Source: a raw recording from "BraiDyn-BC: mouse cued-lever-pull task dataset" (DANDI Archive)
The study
25 water-restricted, head-fixed mice were imaged over 15 sessions while learning to pull a lever with the right forelimb within 1 s of a tone and hold it for water. The collection was made to relate cortex-wide activity to movement and learning.

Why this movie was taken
It is one of many recordings, training day 7, not chosen for what it shows. Male VGluT1-Cre::Ai162 mouse, 117 days old, awake; GCaMP6s in excitatory neurons reports population calcium, not single cells. Dorsal cortex through intact skull: olfactory bulbs top, visual cortex bottom, left hemisphere left. Left panel: blue-excited fluorescence. Right: blue minus violet dF/F against each pixel's 25th percentile in the clip, -4.1% (black) to +28.0% (white); some blood-flow signal remains on vessels. 199 frames, 0-59.4 s, 0.3 s apart, each averaging 9 raw frames, so faster events blur. Scale not recorded. Tones (0.2 s): 3.9, 8.6, 14.1, 21.4, 59.1 s; successful pulls follow those at 14.1 and 59.1, too-short pulls 3.9 and 21.4, none in time 8.6. Water: 14.8 s. Longer pulls: 14.4-16.7, 21.6-24.5 s; brief ones throughout. Licks: 14.9, 21.9-23.9 s.

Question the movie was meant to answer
Does activity across the dorsal cortex change around tones, pulls, licks, water or other movement, and if so where and when?

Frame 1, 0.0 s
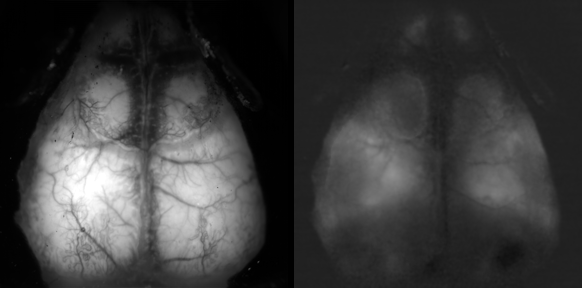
The dorsal cortex of this awake mouse is already active before any cue, mainly in sensorimotor territory. Excitatory neurons in both hemispheres carry GCaMP6s, which brightens when spiking and synaptic input raise their calcium; each patch of signal pools many cell bodies and their neuropil. From front to back lie the olfactory bulbs, the frontal motor areas, the somatosensory map of limbs, trunk and face, and the visual cortex. The motor and somatosensory areas are densely interconnected, and the callosum links the hemispheres. The right forelimb is driven and sensed mostly by left cortex, so the task asks whether tone, pull and water recruit that side alone or a wider network.

Now calcium is moderately raised in central and lateral parietal cortex on both sides, probably limb, trunk and face somatosensory areas, and somewhat more strongly on the left. Frontal cortex and the olfactory bulbs are only weakly raised, while visual cortex sits near its low baseline, with a sharp boundary between it and the active zone. The first tone is 3.9 s away, so this is not a response to it; body or whisker movement, or spontaneous activity, could explain it. The dark vessels and midline sinus absorb light and do not mark silent neurons.

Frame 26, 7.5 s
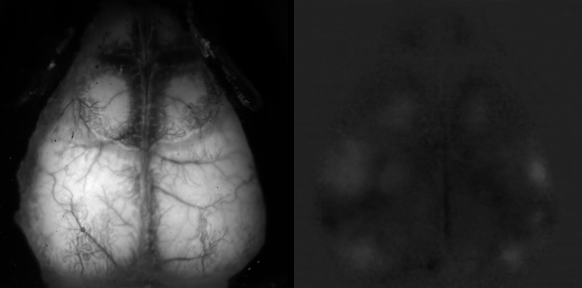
The sensorimotor cortex falls out of its active state and stays mostly quiet, with only weak, changing patches. By 1.2 s the parietal signal has shrunk to small medial patches in both hemispheres, probably limb or trunk areas, and by 2.4 s much of this territory lies below its baseline. GCaMP6s in other work takes about a second to decay, so the excitatory population probably cut its firing near the start. As it dims, paired strips beside the posterior midline, probably retrosplenial cortex, brighten faintly.

After the 3.9 s tone and the too-short pull at 4.1 s, sensorimotor cortex gives a weak, brief response. At 4.2-4.5 s frontal, limb and lateral parietal cortex rise together to only about 2-5% on both sides, and the midline sinus brightens for one frame; little remains by 5.1 s. Tone and pull are too close to separate.

By 6.3 s, modest paired activity rises in frontal motor, lateral somatosensory and posterolateral visual areas, then mostly fades by 7.5 s. Its bilateral layout suggests shared callosal or thalamic drive. The body was nearly still at 6-8 s, so spontaneous activity fits better than movement or the tone.

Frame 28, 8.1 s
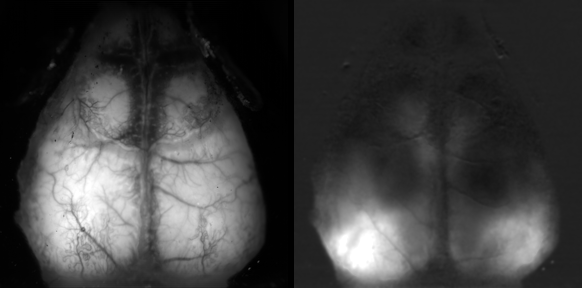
The visual cortex of both hemispheres switches from near-quiet to strongly active within about half a second. Small posterolateral foci, left over from the earlier weak activity, strengthen by 7.8 s, most clearly on the left. By 8.1 s calcium is high across most of visual cortex, about 26% above baseline on the left and 17% on the right, with weaker spread into lateral parietal cortex and strips beside the midline, probably retrosplenial and medial frontal motor areas. Central parietal limb and trunk cortex stays dim, so this is not a uniform cortical surge.

The rise precedes the 8.6 s tone, so the tone cannot have caused it, and no lever pull is recorded near it. The fast bilateral onset suggests shared drive, perhaps from the thalamus: a change in what the mouse sees, an eye movement or a spontaneous burst could each provide it. The fine relief along vessels and debris reflects an image displacement of about a fifth of a pixel that debris shares with cortex; it may come from image alignment, so it is not good evidence of body movement.

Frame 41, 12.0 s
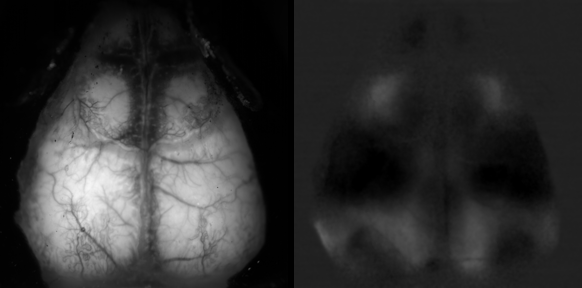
The visual cortex fires in repeated bursts, one of them joined by nearly the whole dorsal cortex, before sensorimotor areas go quiet. The first burst has largely subsided by 8.7 s, while weak activity spreads through parietal cortex. By 9.3 s visual cortex surges again, far more on the left, with moderate activity in somatosensory and frontal motor areas of both hemispheres. The olfactory bulbs also rise, strongest at 10.2 s, perhaps through sniffing.

This wide recruitment follows the 8.6 s tone, which brought no timely pull, so cortex can activate broadly without one. Body movement was above the session average at 8-10 s, so movement or sound-evoked arousal could explain the sensorimotor part, but visual activity was already under way.

After a lull at 10.8 s, visual cortex rebounds on both sides at 11.1-11.4 s with paired frontal patches. The body is nearly still at 10-12 s and no tone or pull precedes this closely, so this burst needs no body movement. By 12.0 s it fades to its margins, the anterolateral frontal patches persist, and parietal somatosensory cortex drops well below baseline. Reduced firing probably explains that drop, though incompletely corrected blood-volume change could deepen it.

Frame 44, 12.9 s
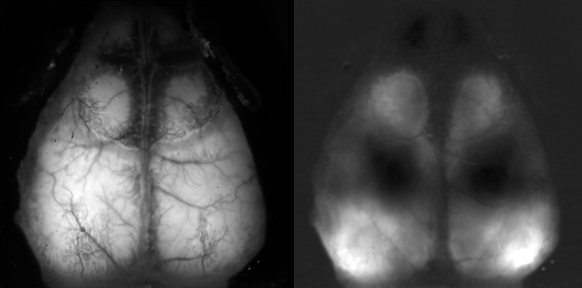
The visual cortex fires another strong burst in both hemispheres, this time preceded by growing frontal activity. Until 12.3 s cortex stays mostly quiet. By 12.6 s the anterolateral frontal motor patches strengthen, more on the left, and a small posterolateral visual focus grows on the right. Within the next 0.3 s calcium rises across visual cortex, fills more of frontal cortex and increases moderately in strips beside the midline.

The right posterolateral focus is now among the brightest areas, so the left bias of earlier bursts is not fixed. Limb and trunk somatosensory cortex remains below baseline at its core, although its lateral surroundings recover. This frontal-visual pairing, also seen at 11.4 s, suggests a recurring network state, perhaps driven by thalamus or arousal.

The burst comes before the 14.1 s tone and any recorded lick, the last pull was at 4.1 s, and body movement is below average, so none of these readily explains it. An eye movement or spontaneous activity could; the frontal lead does not prove that frontal cortex drives visual cortex.

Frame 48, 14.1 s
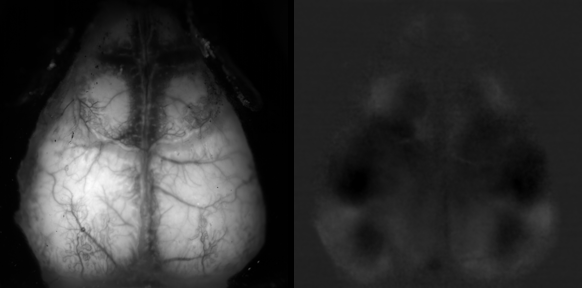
The cortex shuts down its visual-frontal burst in sequence and reaches the 14.1 s tone in a low-activity state. Visual cortex drops first: its calcium halves by 13.2 s, and by 13.5 s a paired core, probably in primary visual cortex, is dimmer than its surroundings. Frontal motor cortex instead keeps climbing, peaking at 13.5 s at about 18% on the left and 11% on the right, then fades to weak anterolateral remnants. The frontal activity thus both preceded and outlasted the visual burst, so the two regions are only loosely coupled.

Central limb and trunk cortex recovers to about baseline by 13.5 s but slips slightly below it again by 14.1 s, while the deepest trough moves to lateral parietal cortex, probably whisker barrel cortex, on both sides. Reduced firing there is likely, but the fast drops may be exaggerated by blood-volume changes left uncorrected.

This decline begins before the tone, so the tone did not cause it. No strong activity marks the approach to the successful pull so far, even in left forelimb cortex.

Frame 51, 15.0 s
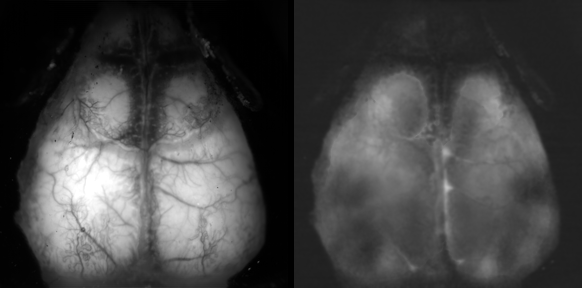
The cortex leaves its quiet state for broad, bilateral activation as the mouse pulls the lever successfully after the tone. Anterolateral frontal and central parietal cortex leave baseline together: both gain about 4-5% between 14.1 and 14.4 s, around pull onset and before water, so neither leads at this sampling, although the frontal patches start higher and become the brightest. Over the next 0.6 s calcium climbs steadily through lateral frontal and central parietal cortex, probably forelimb, trunk and face sensorimotor areas. The left anterior parietal signal is somewhat stronger, fitting right forelimb use, but the right hemisphere joins too, so posture, facial movement or arousal probably contribute.

The recruitment is uneven. Lateral parietal cortex, probably barrel cortex, and the visual core recover but stay dimmer than their surroundings, unlike in the earlier visual bursts. Since the rise begins before water (14.8 s) and the lick (14.9 s), these could only add to it; tone and pull cannot be separated here.

The midline sinus and its joining veins brighten abruptly at 14.4 s, probably from changed venous blood or local movement during the pull, not neuronal firing. Residual blood signal may also inflate the diffuse cortical rise.

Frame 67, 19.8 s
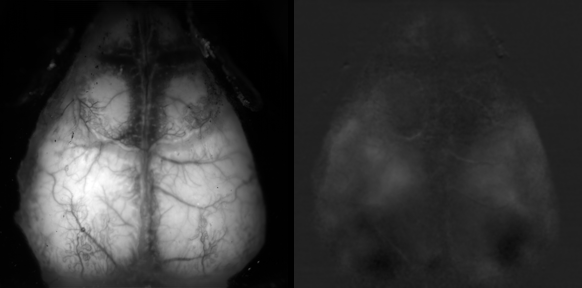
The cortex sustains broad activation through the rewarded pull, then shuts down region by region. Anterolateral frontal motor cortex peaks at 15.6 s, about 20% on the left, and is already declining while the lever is still held; central parietal cortex, probably limb and trunk somatosensory, builds on both sides to 16.5 s, just before release at 16.7 s. Frontal cortex thus acts mainly early in the pull, while limb cortex follows its whole course. The right limb area now slightly exceeds the left, so right forelimb use alone cannot explain the pattern. Barrel cortex stays relatively dim.

The midline sinus signal flickers: it almost vanishes at 15.3 s, returns from 15.6 to 16.5 s, fades at 16.8 s and is gone by 17.1-17.4 s. Its end brackets lever release, but the dip during the hold, shortly after the lick, means strain on the lever cannot be the whole cause.

Frontal cortex halves by 17.4 s and limb cortex only by 18.6 s. Slow GCaMP6s decay contributes, yet body movement is highest at 16-18 s, so sensory input from limb or posture probably continues. The olfactory bulbs peak late, around 18.0 s, possibly with sniffing. By 19.8 s only weak parietal activity remains, and posterolateral visual cortex falls below baseline on both sides, probably through reduced firing or residual blood signal.

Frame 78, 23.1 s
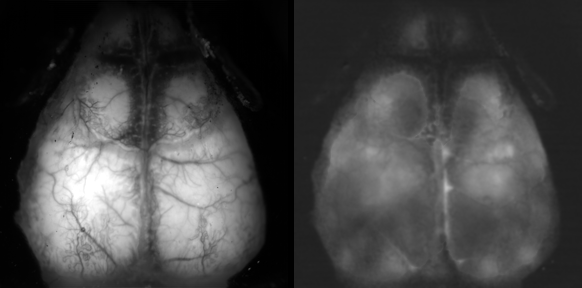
The sensorimotor cortex repeats much of its rewarded-pull pattern, now without water. Before the 21.4 s tone it is mostly quiet, with weak paired activity in lateral parietal, probably barrel, cortex and small posterolateral visual foci. At pull onset, 21.6 s, calcium rises only faintly; within 0.6 s anterolateral frontal motor cortex reaches its peak, about 16% on the left, and central parietal cortex is strong, while medial frontal cortex stays dimmer. Frontal cortex then declines while parietal cortex keeps building. Separate parietal patches, clearest on the right, probably represent different limb territories.

Reward is therefore not needed for this state. Pulling and licking overlap, so their contributions cannot be separated; in other work anterolateral frontal cortex helps control licking. Frontal cortex is somewhat stronger on the left and limb cortex on the right, a pattern that exceeds simple control of the right forelimb.

The sinus brightens at 21.6 s, dims by 22.2 s and returns by 23.1 s during one continuous pull, as it also flickered during the rewarded one. Both dips follow the first lick by a fraction of a second, so licking may contribute. The olfactory bulbs fluctuate alongside it, so blood or movement may contribute there, weakening the sniffing explanation.

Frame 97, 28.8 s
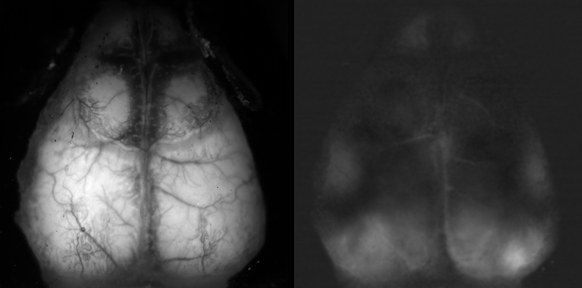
The cortex ends its pull-related state in the same order as in the rewarded pull, then hands activity over to visual cortex. Limb and trunk cortex peaks on both sides at 24.0-24.3 s, just before release at 24.5 s, whereas frontal motor cortex has been declining since early in the pull and is dim by 25.8 s; the parietal patches halve only by about 26.1 s and linger until about 27.0 s. This repeated order without water again suggests that frontal cortex acts mainly early while limb cortex carries lasting somatosensory input, helped by slow GCaMP6s decay.

Posterolateral visual cortex rises as the parietal signal begins to wane, clearly by 25.2 s, dips at 27.9 s and rises again by 28.8 s, strongest in a right focus. Paired lateral patches, probably face or secondary somatosensory cortex, join it, while frontal and central parietal cortex stay low. No tone, lick or pull accompanies this second rise, so spontaneous drive, eye movement or whisking is plausible.

The olfactory bulbs peak around 24.9-25.5 s, when the sinus has already dimmed, so the two are less tightly linked than I suggested and sniffing remains possible.

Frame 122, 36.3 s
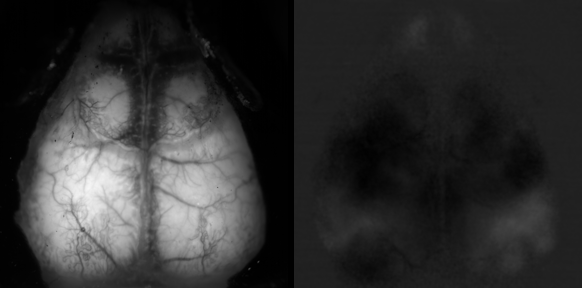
The visual cortex keeps bursting with no tone or lick, while sensorimotor cortex moves largely the other way. Just after a brief pull at 29.0 s, visual cortex rises on both sides and limb cortex joins weakly. With the body nearly still, visual cortex bursts again at 30.6 s, about 15% above baseline on each side; by 31.2 s a paired core, probably primary visual cortex, is dimmer than its surroundings, and limb and lateral parietal cortex drop below baseline.

By 32.1 s visual cortex bursts intensely, over a far wider area on the left. The next brief pull is recorded at 32.4 s, so it did not start this burst. Frontal motor cortex barely joins, so the frontal-visual pairing I proposed at 12.9 s is not obligatory. After that pull, frontal and parietal activity returns at 33.0-33.6 s around a barrel-cortex trough, and the olfactory bulbs rise.

Paired posterolateral visual patches persist until 35.1 s, then flare at 35.4-35.7 s into one of the strongest bursts so far, about 25% on the right and 20% on the left, with lateral parietal and medial frontal cortex. No pull is near it and body movement is low, so an eye movement or spontaneous drive fits better. By 36.3 s it has collapsed, leaving sensorimotor cortex and the left visual core below baseline, probably through reduced firing, with residual blood signal possibly contributing.

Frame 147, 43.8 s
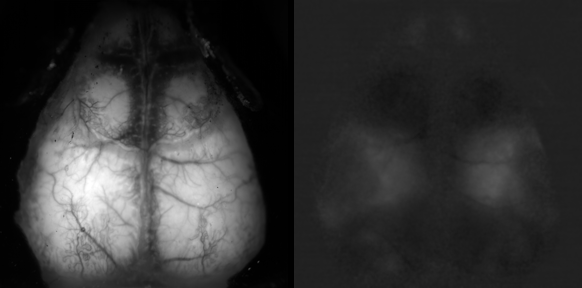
The sensorimotor cortex switches from its trough into a broad active state just after a brief pull at 37.2 s, then re-ignites more weakly after two later pulls. The sinus brightens during the pull, and by 37.5 s calcium reaches about 8% in left anterior parietal cortex, probably forelimb, against about 3% on the right, while posterolateral visual cortex stays below baseline on both sides, reversing the pattern at 36.3 s. This left bias fits a right-forelimb pull. By 38.7 s lateral frontal and lateral parietal cortex are equally active on both sides, although body movement is low at 38-40 s, so activity outlasts the pull itself.

The state fades by 40.2 s. A pull at 40.6 s is followed by a small bilateral parietal rise at 40.8 s, slightly larger on the left, and then by the olfactory bulbs at 41.1-41.4 s, without a clear sinus signal, which again allows sniffing.

At 42.6 s only faint paired lateral patches, probably barrel cortex, remain. A pull at 43.0 s is followed by limb and trunk activity on both sides, peaking at 43.5 s and stronger on the right, while frontal motor cortex stays at or below baseline. Limb cortex can therefore respond around a brief pull without sustained frontal activity, probably through sensory feedback from the limbs and body, and not only from the right forelimb.

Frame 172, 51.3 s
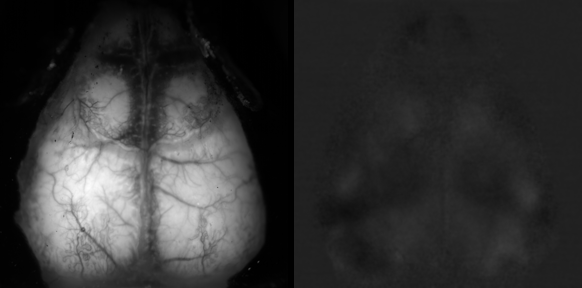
The limb and trunk cortex switches on in both hemispheres after each brief pull and off between them. The activity after the 43.0 s pull collapses by 45.0 s, when lateral parietal and posterolateral visual cortex also sink below baseline. By 46.2 s only a small right lateral patch, probably face or barrel cortex, is weakly active. Limb cortex returns at 46.8-47.4 s, after a pull at 46.6-46.8 s, fades by 48.3 s, and returns with similar strength at 49.5-49.8 s, after a pull at 49.4 s, to be gone by 50.7 s.

These rises reach only about 3-5%, well below those of the long pulls, and begin within about 0.3 s of the pull. They are near-symmetrical, slightly larger in left forelimb cortex after the 49.4 s pull, so posture and general sensory feedback probably add to the right forelimb's contribution.

Frontal motor cortex stays dim during each limb episode and rises faintly between them, at 48.3-48.9 and 51.3 s. A small, brief pull thus recruits limb cortex without clear frontal activity, unlike the long pulls.

The sinus brightens slightly with both pulls and faintly again at 48.9 s without one, so blood or movement signal may add to the limb rises. By 51.3 s limb cortex is near or slightly below baseline, leaving weak paired barrel patches and right-biased visual activity.

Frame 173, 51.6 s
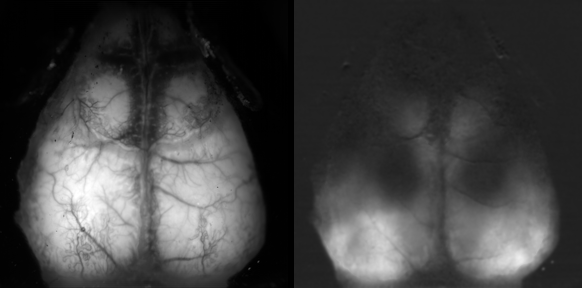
The visual cortex of both hemispheres ignites within 0.3 s, as abruptly as at 32.1 and 35.4 s. The left visual area jumps from partly below baseline to about 20% above it across most of its extent, while on the right the weak posterolateral activity seen at 51.3 s becomes the strongest focus there. So steep a rise with a slow indicator implies that many excitatory neurons fired almost together, faster than blood-volume changes usually develop.

Strips beside the midline, probably retrosplenial cortex, and medial frontal patches join moderately, much as at 8.1 s. In other work these regions are linked to visual cortex, so a shared visual-medial network is plausible. Limb and trunk cortex stays near baseline, and the midline sinus remains dark, unlike during the long pulls.

No tone, lick or pull explains this: the last brief pull was at 49.4 s, and body movement is well below average at 50-52 s. An eye movement, a change in arousal or spontaneous thalamic input remains plausible.

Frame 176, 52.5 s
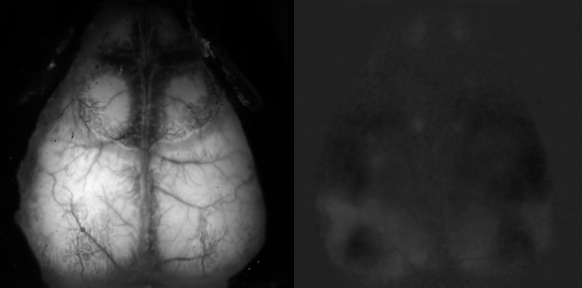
The cortex passes its burst forward from visual to frontal areas, then shuts down within a second. Visual calcium is already falling by 51.9 s, just as activity fills frontal motor cortex on both sides, mainly its anterolateral part, and spreads along the lateral parietal margin, while limb and trunk cortex stays near baseline. Frontal cortex peaks after visual cortex here but began rising before it at 12.6 s, so neither consistently leads; a shared drive reaching them at different times is plausible.

By 52.2 s both regions have collapsed, leaving small medial frontal spots. At 52.5 s the visual core is below baseline, most clearly on the left, inside a weakly active rim, and lateral parietal, probably barrel, cortex dips below baseline. This resembles the 12.9-14.1 s sequence, suggesting a recurring network pattern. Firing probably stops abruptly, perhaps through inhibition, but so fast a fall for GCaMP6s may be exaggerated by residual blood signal.

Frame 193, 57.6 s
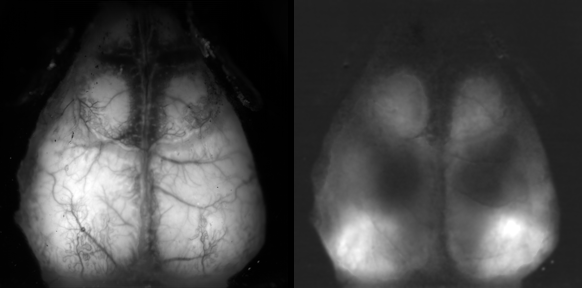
The visual cortex bursts twice in both hemispheres, the second time bringing frontal motor cortex with it. After lateral parietal and visual cortex sink deeply at 53.4 s, visual cortex bursts at 54.0 s, more strongly on the left, with strips beside the midline and medial frontal cortex. A brief pull is recorded at 54.1 s, within the same 0.3 s, so which came first cannot be told. The burst spans most of visual cortex, but its left core, probably in primary visual cortex, already lags its surroundings and by 54.3 s is clearly dimmer than the rim, so the rim holds its activity longer.

That state collapses by 55.2 s. Limb and trunk cortex then rises at 55.5-56.1 s without a recorded pull, stronger on the right with a separate right lateral focus, while the visual core falls below baseline; only weak patches remain at 56.7 s. The balance then reverses: left visual cortex ignites at 57.3 s with a small right focus, and by 57.6 s both sides are intensely active, frontal cortex joins moderately, and central limb cortex stays near baseline.

This recurring frontal-visual state suggests shared thalamic or arousal drive. The second burst precedes the 59.1 s tone, no pull is near it and body movement is low, so eye movement or spontaneous activity are the better candidates. The sinus stays dark, unlike during the long pulls.

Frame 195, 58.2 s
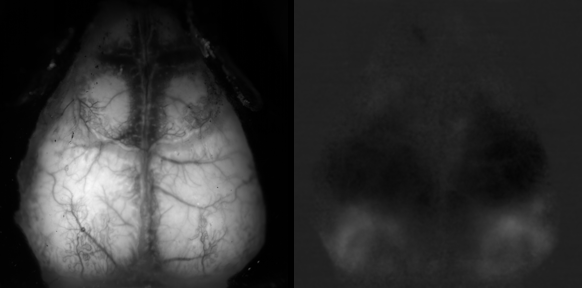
The cortex shuts its visual-frontal burst down within 0.6 s and again sinks into a parietal trough. Visual and frontal calcium fall together by 57.9 s. By 58.2 s frontal motor cortex is near baseline, while visual cortex keeps a weak bilateral rim around a dimmer core, probably primary visual cortex. Frontal activity therefore does not outlast visual activity this time, so the forward sequence I called recurring at 52.5 s is not fixed.

What does recur is the aftermath: limb and lateral parietal, probably barrel, cortex drops well below baseline on both sides, deepest on the right, as after the bursts at 12.9 and 51.6 s. Withdrawal of thalamic drive or inhibition could silence it. Lateral parietal calcium falls faster than GCaMP6s usually decays, so residual blood signal may exaggerate the drop.

The 59.1 s tone is still 0.9 s away, so this shutdown is not a response to it. As at 14.1 s, sensorimotor cortex is quiet shortly before a tone that brings a successful pull, but two cases cannot show that quiet aids success.

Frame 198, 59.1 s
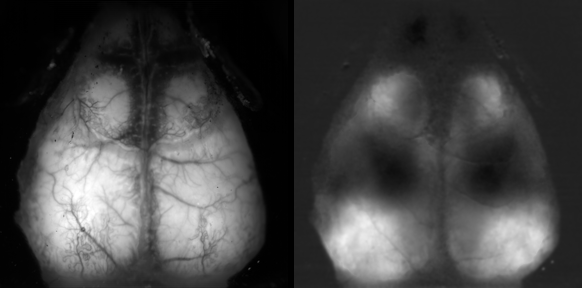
The visual cortex re-ignites only about a second after its last burst, and frontal motor cortex follows, so the mouse meets the 59.1 s tone with much of its cortex active. At 58.5 s the right visual core is still below baseline while a weak left focus strengthens. By 58.8 s calcium is high across visual cortex on both sides, more on the left, and frontal cortex has begun to rise. By 59.1 s the right side has nearly caught up, anterolateral frontal patches are strong, and strips beside the midline, probably retrosplenial cortex, join moderately.

The visual burst and frontal onset precede the tone, though the final frontal increase, from about 5% to 15% on the left, falls in the same 0.3 s as the tone and may include a response to it. Lateral parietal cortex recovers, but the core of central limb and trunk cortex stays below baseline. My 58.2 s suggestion of sensorimotor quiet before successful pulls therefore fails for frontal cortex. No pull is recorded near this burst, so arousal, an eye movement or spontaneous activity could supply the shared drive.

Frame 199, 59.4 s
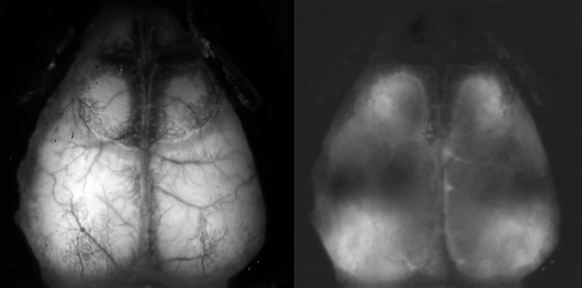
The sensorimotor cortex begins to climb out of its trough just after the 59.1 s tone, while the visual burst starts to wane. No pull is logged before the clip ends, so this change precedes the logged start of the successful pull and may reflect the tone, preparation or the first limb movement. Limb and trunk cortex rises above baseline on both sides, slightly further on the right, so this first change shows no left bias for the right forelimb. The darkest remaining parietal patches lie more laterally, probably in barrel cortex. Frontal motor cortex stays active and widens slightly as visual calcium falls, so it again outlasts the visual peak.

The sinus's right margin and the mouths of its joining veins brighten abruptly, as near pull onset at 14.4 s. Cortex as a whole shows no measurable sideways shift, so a local venous or sinus change is likelier than a sideways brain movement; such a signal could also inflate the parietal recovery. Its appearance before the logged pull suggests that body or limb effort has begun.

Tone, preparation and the end of the earlier burst cannot be separated here. The recording stops before showing whether broad parietal activation follows, as it did after 14.4 and 21.6 s.

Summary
The dorsal cortex pools excitatory firing across linked sensory and motor areas, and here it switched among several bilateral states. Visual cortex burst about a dozen times, often by 15-25% within 0.3-0.6 s (8.1, 9.3, 11.4, 12.9, 29.4, 30.6, 32.4, 35.4, 51.6, 54.0, 57.6 and 58.8-59.4 s), often but not always with frontal motor cortex. Limb, trunk or barrel cortex was commonly at or below baseline around these bursts, though parietal areas joined around 9.3 s.

Around both long pulls, frontal and central parietal cortex became strongly active (14.4-18.9 and 21.6-27.0 s). Frontal cortex peaked 0.6-1.2 s after pull onset and declined while the lever was still held; limb cortex built up until release and faded last. Limb cortex also rose, by only a few percent, after every brief pull, and at 55.8 s without one. Common thalamic or arousal drive probably coordinates the hemispheres, while slow GCaMP6s decay prolongs each episode and residual blood signal may distort some rises and drops.

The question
Yes for pulls and movement, only partly for the rest. Limb cortex rose on both sides within about 0.3-0.6 s of all nine brief pulls and much more during the two long ones, and its level followed body movement (correlation about 0.8 over 2 s bins; 0.7 in this mouse's rest recording). A small left bias in anterior forelimb or face cortex after brief pulls (about 4.3% against 3.0%) fits the right forelimb, but it depends on the exact area, is less consistent at rest and disappears during long pulls. The second long pull had no water, so reward is not required. Tone, pull, licking and general movement cannot be separated there. The 3.9 s tone and its pull brought only a weak, brief rise; visual activity preceded the 8.6 and 59.1 s tones. Visual bursts followed body movement poorly, several came while the body was nearly still, and similar bursts occurred in the same mouse at rest without tones or water, so they are not task responses. A distinct response to water or to the single lick at 14.9 s cannot be isolated. The final pull falls after the clip. Two long pulls cannot show learning.

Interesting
First, lateral parietal cortex dipped below baseline after about half of the visual bursts (for example 14.1, 31.5, 36.3, 53.1, 58.2 s), but it was often low before them too. Networks may compete through thalamic switching or inhibition. I am moderately sure of the pattern, not of the mechanism; relating many bursts to pupil, whisker and eye video, then silencing thalamus, would test it. Abnormal epileptiform events in some GCaMP6 mouse lines are typically absent from visual cortex [PMC5604087], so they are a poor match, but field potentials would settle it.

Second, a paired core, probably primary visual cortex, became about 2-3% darker than its rim as some bursts ended (13.5, 31.2 s; left-biased at 52.2-52.5 and 54.3 s), but not after 35.4 or 57.6 s. It may stop firing earlier than higher visual areas, or have a larger blood response; fluorescence from an activity-independent marker also changes with blood flow, differently across cortex [PMC12119086]. Retinotopic mapping, electrophysiology and a GFP control would help.

Third, frontal cortex peaked early and limb cortex late in both long pulls, and brief pulls raised limb cortex with little consistent frontal activity. Frontal cortex may serve initiation or licking and limb cortex continued sensory feedback. With only two long pulls confidence is low; aligning many pulls to limb video, with passive lever movement as comparison, would test it.

